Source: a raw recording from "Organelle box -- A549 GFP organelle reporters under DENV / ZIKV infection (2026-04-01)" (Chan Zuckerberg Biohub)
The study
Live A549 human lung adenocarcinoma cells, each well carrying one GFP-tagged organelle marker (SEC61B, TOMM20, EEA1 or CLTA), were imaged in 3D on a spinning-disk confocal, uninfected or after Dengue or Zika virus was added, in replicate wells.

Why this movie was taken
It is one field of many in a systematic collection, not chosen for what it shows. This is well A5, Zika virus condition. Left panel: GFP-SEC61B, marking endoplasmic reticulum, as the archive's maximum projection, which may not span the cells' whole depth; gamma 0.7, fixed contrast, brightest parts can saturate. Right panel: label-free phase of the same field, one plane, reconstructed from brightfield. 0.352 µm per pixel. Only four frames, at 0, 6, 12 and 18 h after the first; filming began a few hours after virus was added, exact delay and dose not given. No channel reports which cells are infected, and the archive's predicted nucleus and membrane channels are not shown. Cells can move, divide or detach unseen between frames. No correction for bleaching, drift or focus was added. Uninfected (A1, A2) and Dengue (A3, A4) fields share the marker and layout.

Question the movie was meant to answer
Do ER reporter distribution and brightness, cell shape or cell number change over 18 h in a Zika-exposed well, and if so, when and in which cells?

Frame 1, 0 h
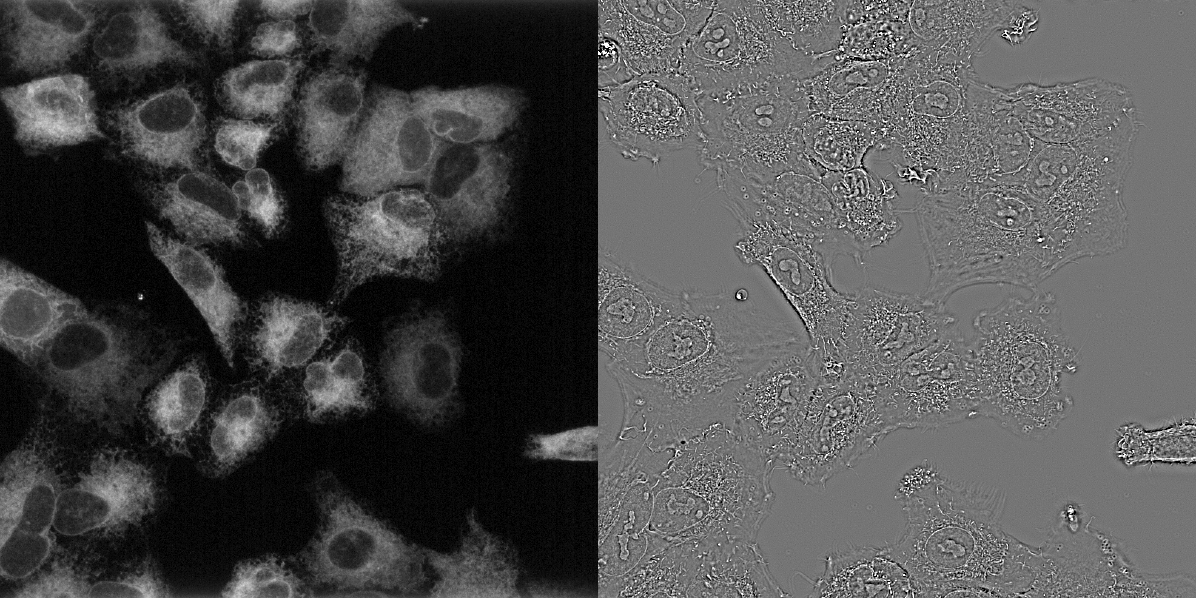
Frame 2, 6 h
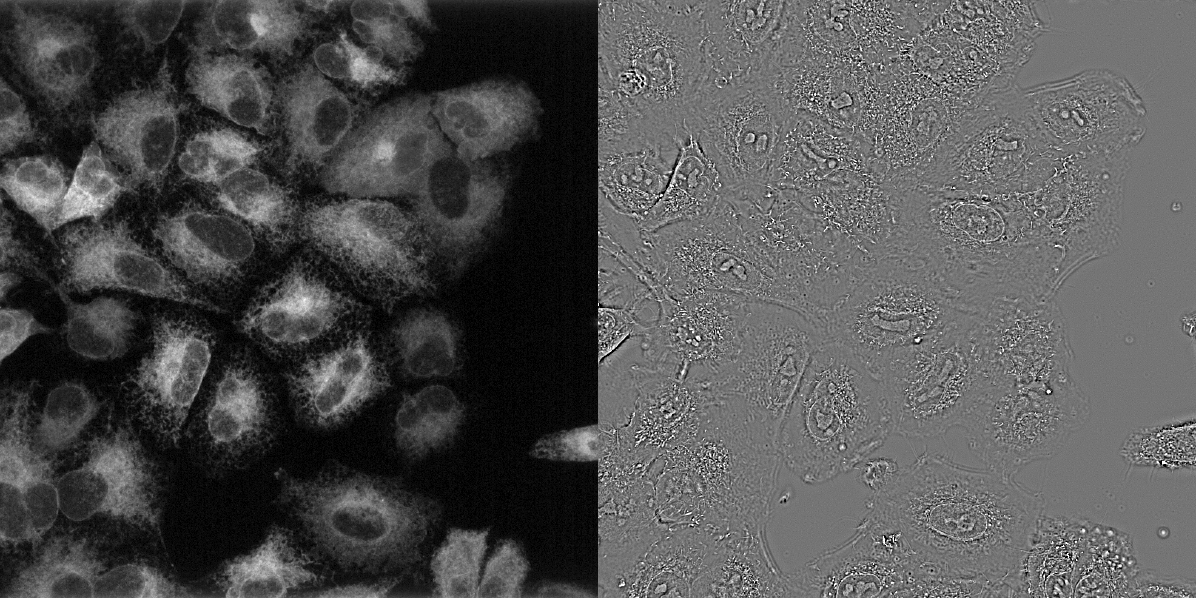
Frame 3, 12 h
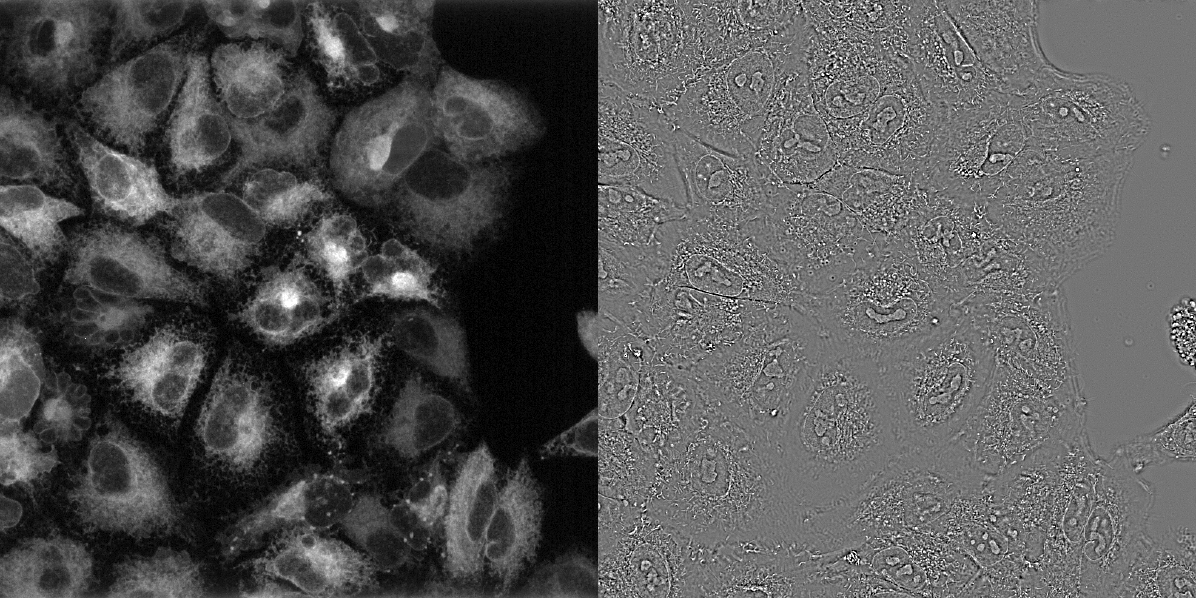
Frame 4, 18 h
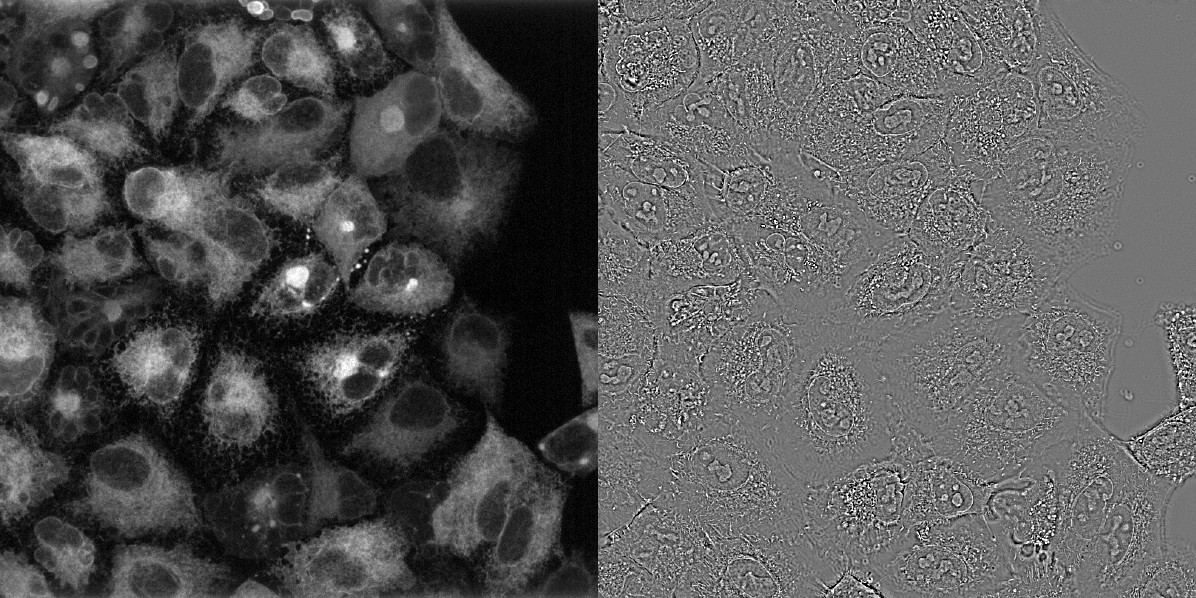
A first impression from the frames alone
A juxtanuclear SEC61B patch grows into a wedge, then rounds into a smooth disc. The patch appears at 6 h, is a large angular wedge pressed against the nucleus at 12 h, and is a smooth-edged disc at 18 h without becoming brighter. The surrounding ER stays even. Growth followed by rounding suggests, as inference, that recruitment of membrane and shaping of the body are separate steps. Rounding could come from a contracting vimentin cage, cohesion between stacked membranes, or release from pressure by the nucleus. A static infection time course would miss this order of events.

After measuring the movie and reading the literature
One ER clump grows wedge-shaped, then becomes round
In one cell of a Zika-exposed well, a clump of endoplasmic reticulum beside the nucleus grew into a wedge by 12 h and was a smaller-signal round disc by 18 h; one cell in a second Zika well did much the same, but other clumps kept growing while they rounded, so separate growing and shaping steps are not established.

The shape change is real; the two-step rule drawn from it is not established. In one cell of a Zika-exposed well the endoplasmic reticulum gathers into a body beside the nucleus: a patch of 39 µm2 at 6 h, a 67 µm2 wedge along the nuclear edge at 12 h, a 59 µm2 disc at 18 h. From 12 to 18 h circularity rises from 0.71 to 0.93 and aspect ratio falls from 2.0 to 1.1. The disc is also dimmer: its peak falls by about a quarter and its excess signal by half, with the frame's cell signal constant. Dimming, added noise or blur applied to the wedge do not reproduce the disc.

The full sequence was seen in two cells, the index and one in another Zika well. There the change in aspect ratio (1.88 to 1.21) is secure, but its circularity could nearly be imitated by blur, its edge did not sharpen, and at the loosest outline it became slightly less round.

A wider count gives a mixed result. After correcting a mispairing of my own, 8 of 10 hand-picked Zika bodies became rounder at half height, but clearly only 6 at a looser outline, and aspect ratio fell in 5. Of the 8, four lost projected area and four gained it, so rounding often accompanies growth. Automatic detection finds round bodies only at 12 and 18 h: 4 of 107 and 14 of 129 regions in three Zika fields, 6 of 36 and 6 of 39 in one Dengue field, none of 235 in two uninfected fields. Four of the 14 lie in one abnormal cell and one is haze. Median shape did not change significantly.

The body is most likely, by inference, a flavivirus-induced ER cluster. No channel shows infection, viral protein or vimentin, so cause and mechanism are untested. Nearest is PMC10754076, where live imaging of Zika-infected HeLa cells shows ER clusters growing, merging and converging beside the nucleus at these sizes. PMC13288479 shows, in fixed A549 cells, Zika and West Nile replication membranes gathered on one side of the nucleus in a vimentin cage. What is left as new is a late wedge-to-disc order in two cells, and videos of the first paper, not seen, may show it.

The projection could have produced part of this: a flattened body turned with the nucleus would look wedge-like, then round. Only the archive's z-stacks can exclude that, and only shorter intervals can separate growth from shaping. The dataset has no paper.

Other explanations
1. Growth and rounding are one continuous process sampled every 6 h (about 50%): for, 4 of 8 rounding bodies still gain area; against, the index and ZIKV2_3 cells, where elongation comes between.
2. Passive relaxation after the nucleus moves (about 30%, may coexist): for, by eye the 12 h face follows the nucleus and the 18 h one does not. Not measured.
3. Same solid seen from another angle in the projection (about 20%): not excludable in 2D. For, nucleus and body shift together in both cells. Against, peak dims and edge sharpens in the index cell, though in ZIKV2_3 neither occurs (0.65 -> 0.61; 0.19 -> 0.17).
4. Loss of reporter or late/dying-cell remodelling (about 25%, may coexist): for, index excess -53%, three other bodies lose 68-69%, surrounding ER smoother by eye; against, excess rises in 4 of 10.
5. Disc is a new body (about 10%): for, six unseen hours; against, same juxtanuclear site and similar area.
6. Reporter clumping unrelated to virus (about 10%): against, 0 of 235 regions in uninfected wells; only two fields.
7. Focus, bleaching, saturation (about 3% for the index; higher, about 10%, for the ZIKV2_3 circularity).

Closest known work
Nearest: PMC10754076 (opened, text passages; figures and videos not seen). Live ER imaging of Zika-infected HeLa cells: clusters grow, merge and converge into perinuclear compartments of 50-300 µm2; also Dengue. Same: growth and juxtanuclear concentration at these sizes. Differs: HeLa, other ER marker; no wedge-to-disc rounding in the passages read.
PMC13288479 (opened): fixed A549, West Nile and Zika; replication vesicles gather on one side of the nucleus within a vimentin cage (calnexin-labelled ER shown for West Nile); share of West Nile cells with circularity >0.6 rises about 16, 65, 80% at 16, 24, 40 h. Differs: that circularity measures a ring becoming a one-sided cluster, not rounding of a formed cluster, and cells are not followed.
PMC9640912 (opened): live ER in Dengue-infected U2OS; perinuclear intensity rises; shape not described in passages read.
PMC5915449 (opened): fixed Vero; perinuclear Zika factory; no live shape sequence.
PMC12968617 (abstract opening only): vimentin shrinks to a cage. PMC7708840 (abstract opening only): dense central ER matrix.
Left as new: only the late wedge-to-disc shape order, in 2 cells.

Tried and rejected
My own error: in a check two clustered cells of the main movie were mispaired across 12-18 h and a third left out. Re-pairing by least displacement (11-30 px against 45-123 px) gives 10 bodies and replaces the nine-body figures; 8 still round, 2 do not (0.88 -> 0.85 and 0.92 -> 0.83).
Steady growth to 18 h: rejected for the index body. Growth always preceding rounding: rejected, 4 of 8. Dimming always: rejected, excess rises in 4 of 10. Universal rounding: not supported. Zika specificity: rejected, Dengue has round bodies. Dimming, noise or blur making the index disc: rejected by synthetic test. A first detector gave 0 round bodies in uninfected and 14 in Zika movies over all frames, several being globules of one cell; counts are per body, not per cell.

